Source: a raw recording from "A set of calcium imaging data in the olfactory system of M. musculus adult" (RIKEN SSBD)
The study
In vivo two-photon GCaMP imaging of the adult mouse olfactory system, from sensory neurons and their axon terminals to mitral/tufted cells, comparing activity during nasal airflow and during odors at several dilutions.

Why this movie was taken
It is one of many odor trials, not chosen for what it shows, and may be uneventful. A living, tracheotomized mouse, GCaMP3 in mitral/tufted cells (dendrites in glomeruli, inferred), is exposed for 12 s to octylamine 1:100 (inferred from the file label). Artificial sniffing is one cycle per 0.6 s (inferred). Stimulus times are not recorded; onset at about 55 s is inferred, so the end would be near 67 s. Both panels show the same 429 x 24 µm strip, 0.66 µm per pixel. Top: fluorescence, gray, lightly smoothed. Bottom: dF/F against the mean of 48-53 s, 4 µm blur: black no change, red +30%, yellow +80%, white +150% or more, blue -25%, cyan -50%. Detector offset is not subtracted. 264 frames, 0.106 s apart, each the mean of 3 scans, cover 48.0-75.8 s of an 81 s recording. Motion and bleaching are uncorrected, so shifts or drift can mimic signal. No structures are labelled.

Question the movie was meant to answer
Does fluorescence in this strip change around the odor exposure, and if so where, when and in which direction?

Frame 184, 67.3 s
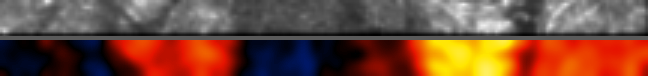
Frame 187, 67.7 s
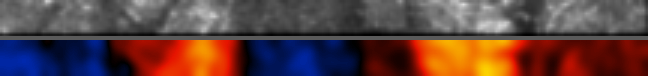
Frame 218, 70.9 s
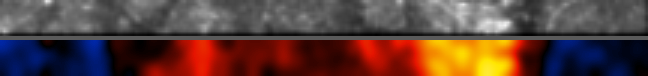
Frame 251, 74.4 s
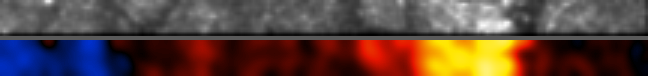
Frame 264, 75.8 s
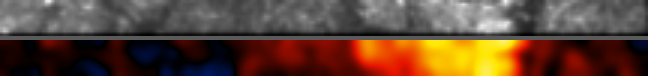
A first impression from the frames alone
After the odor, one excited glomerulus stops pulsing with the sniff but keeps climbing in calcium. Frames: the glomerulus pulses at about 50-80% above baseline until about 68 s. From 69 s its 0.60 s swing nearly vanishes, and its level creeps from about 60% to 75-90% at the end. The thread-rich glomerulus, excited only 0.1 s earlier, is at baseline by 68.2 s. The notes report the same switch in all four trials. Knowledge: GCaMP3 saturation or slow decay can hide pulses, but this glomerulus pulsed clearly at similar levels during the odor, so saturation alone is unlikely. Prolonged glutamate signals after odor are known (PMC8059884). Inference: control may pass from phasic receptor input to tonic glutamate release, or to self-sustaining dendritic or external tufted cell activity. Lingering octylamine is a third possibility, since a sticky amine could be retained in mucus or tubing, but it would have to act without sniff modulation and spare the thread-rich glomerulus. The unusual part is the loss of rhythm combined with a rise.

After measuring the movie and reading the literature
Smell-driven glomerulus stays on, flips its sniff rhythm
In four of four trials of one imaged field, a patch of smell-relay dendrites in a mouse olfactory bulb stays active and brightens after a 12-second octylamine exposure, while its sniff-by-sniff pulsing fades for about two seconds and then returns weakly and roughly upside down.

The tests that would decide the cause cannot be run here: there is no blank trial, odor trace, receptor-terminal recording or airflow change after odor. Odor end (about 67 s) is itself inferred. All four trials are one glomerulus, odor and dilution.

In a tracheotomized mouse given a regular artificial sniff, mitral/tufted dendrites in two neighbouring glomeruli respond to octylamine, pulsing once per sniff. Then they part. The thread-rich one is below 10% dF/F by about 68 s. The other stays bright.

The first reader was right about the next seconds. In 4 of 4 trials this glomerulus loses its pulsing, from 0.32 peak-to-peak in odor to 0.02-0.06 at 69-71 s, then brightens from 0.66-0.82 to 0.89-1.03. The climb is not uniform: two trials dip first and three flatten or turn down near the end. The sniff has not stopped, because other regions keep its rate and nearly its phase. Saturation is unlikely, because equal brightness carried large pulses during odor.

The reader was wrong that rhythm stays lost. From about 71.5 s it returns at 0.090 +/- 0.025, 170 degrees from the odor phase on average. Single cycles oppose the odor phase in 0 of 60 during odor, 5 of 12 in the gap and 25 of 28 late. The returning rhythm is weak, uneven within trials and in three trials 30-40 degrees short of exact inversion.

Could the processing have made this? Three-scan averaging passes 95% of this rhythm and cannot invert it. Sniff-locked lateral shift is at most 0.05 pixel, clipping is negligible, and 93-96% of the glomerulus's pixels invert. Display gamma was undone; unsubtracted detector offset scales amplitudes but not their sign. Axial motion is unmeasured, and the excerpt ends at 75.8 s, so whether the climb continues is unknown.

The cause is inference. Lingering odor (about 40%) could keep a sensitive receptor active while clean inhaled air dilutes the reservoir, turning each push into a dip. A persistent bulb state trimmed by sniff-locked inhibition is about 30%, and release from lateral inhibition about 18%, since several regions rise after offset. Against lingering odor, the initially stronger neighbour goes silent.

The nearest paper I opened reports tonic, non-respiratory glutamate and slow post-odor decay (PMC8059884). What remains new is the sequence locked, unlocked, roughly inverted, with a rise. The source paper and the "afterimage" paper were not readable, so novelty is provisional. Stopping airflow at 70 s while imaging receptor terminals and odor concentration would separate the explanations.

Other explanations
1. Persistent bulb activity (tonic glutamate, mGluR-dependent or external tufted/dendritic plateau), with sniff-locked inhibition carving antiphase dips: about 30%. For: tonic, non-respiratory glutamate signals are known; pulses vanish at a level where they had been large. Against: input unmeasured; a dip-then-climb is not specifically predicted.

2. Release from lateral inhibition when R falls silent: about 18%. For: G68, N and M rise after 67 s, and G68 rises as R falls. Against: disinhibition alone does not remove or invert the rhythm.

3. GCaMP3 saturation or slow decay: about 4%. Matched-level swings oppose saturation and decay cannot rise; a partial ceiling could still shrink the late pulses.

4. Motion, focus or bleed: about 5%. Net shift is 0.2 px and sniff-locked lateral shift 0.05 px or less; 93-96% of C's pixels invert, most where the late gain is largest. R and L0 fall while C rises. Sniff-locked axial motion and tissue outside the plane are not measured.

5. Change in the artificial sniff: about 3%. Other regions keep rate and phase.

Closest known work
Nearest opened: PMC8059884 (passages), iGluSnFR on mitral/tufted dendrites. Same: tonic signals without respiratory coupling; prolonged increases returning slowly after odor offset. Left as new, in the passages read: locked, then unlocked, then roughly inverted rhythm within one response, with a rise after odor.

PMC8578712 (opened, passages): with glutamate receptors blocked, a cyclohexylamine transient is replaced by tonic glutamate; cites Matsumoto 2009 for prolonged mitral responses involving mGluRs. Differs: drug effect during odor.

PMC3578271 (opened, passages): OFF responses in juxtaglomerular neurons. Differs: transient, single cells, no sniff phase in passages read.

PMC5960692 (opened, passages): reproducible post-odor patterns in fly receptor axons and projection neurons despite steep odor offset. Differs: insect, no sniff.

PMC3610170 (opened, passages): offset responses from sniff bursts in awake mice. Differs: here the sniff is imposed and regular.

PMC3761593 (Patterson 2013, odor "afterimage"): could not be opened; title seen in reference lists; perhaps the closest mouse precedent.

Matsumoto 2009, odor-induced persistent discharge of mitral cells: not opened, cited in checks.

PMC6826284 (not opened): deposition of soluble odors in the mouse nose, relevant to retention.

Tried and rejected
- Permanent loss of rhythm, as first claimed: rejected; 25 of 28 late cycles are antiphase.
- Saturation as the cause of the flat interval: opposed by matched-level swings.
- Lateral drift, sniff-locked lateral motion, repeated frames, clipping: checked in 4 of 4, too small.
- Averaging of 3 scans: would pass 95% of a 0.6 s rhythm and cannot invert it.
- Rhythm stopped: rejected by other regions.
- Frequency doubling in the gap: 0.009-0.044 against s.e. about 0.02, not established.
- Bleed from N: inversion is present across C and weaker in the dark gap; slow residual correlation with N is 0.13-0.44.
- Uniqueness to C: rejected; G68 is also far from its baseline phase during and after odor.

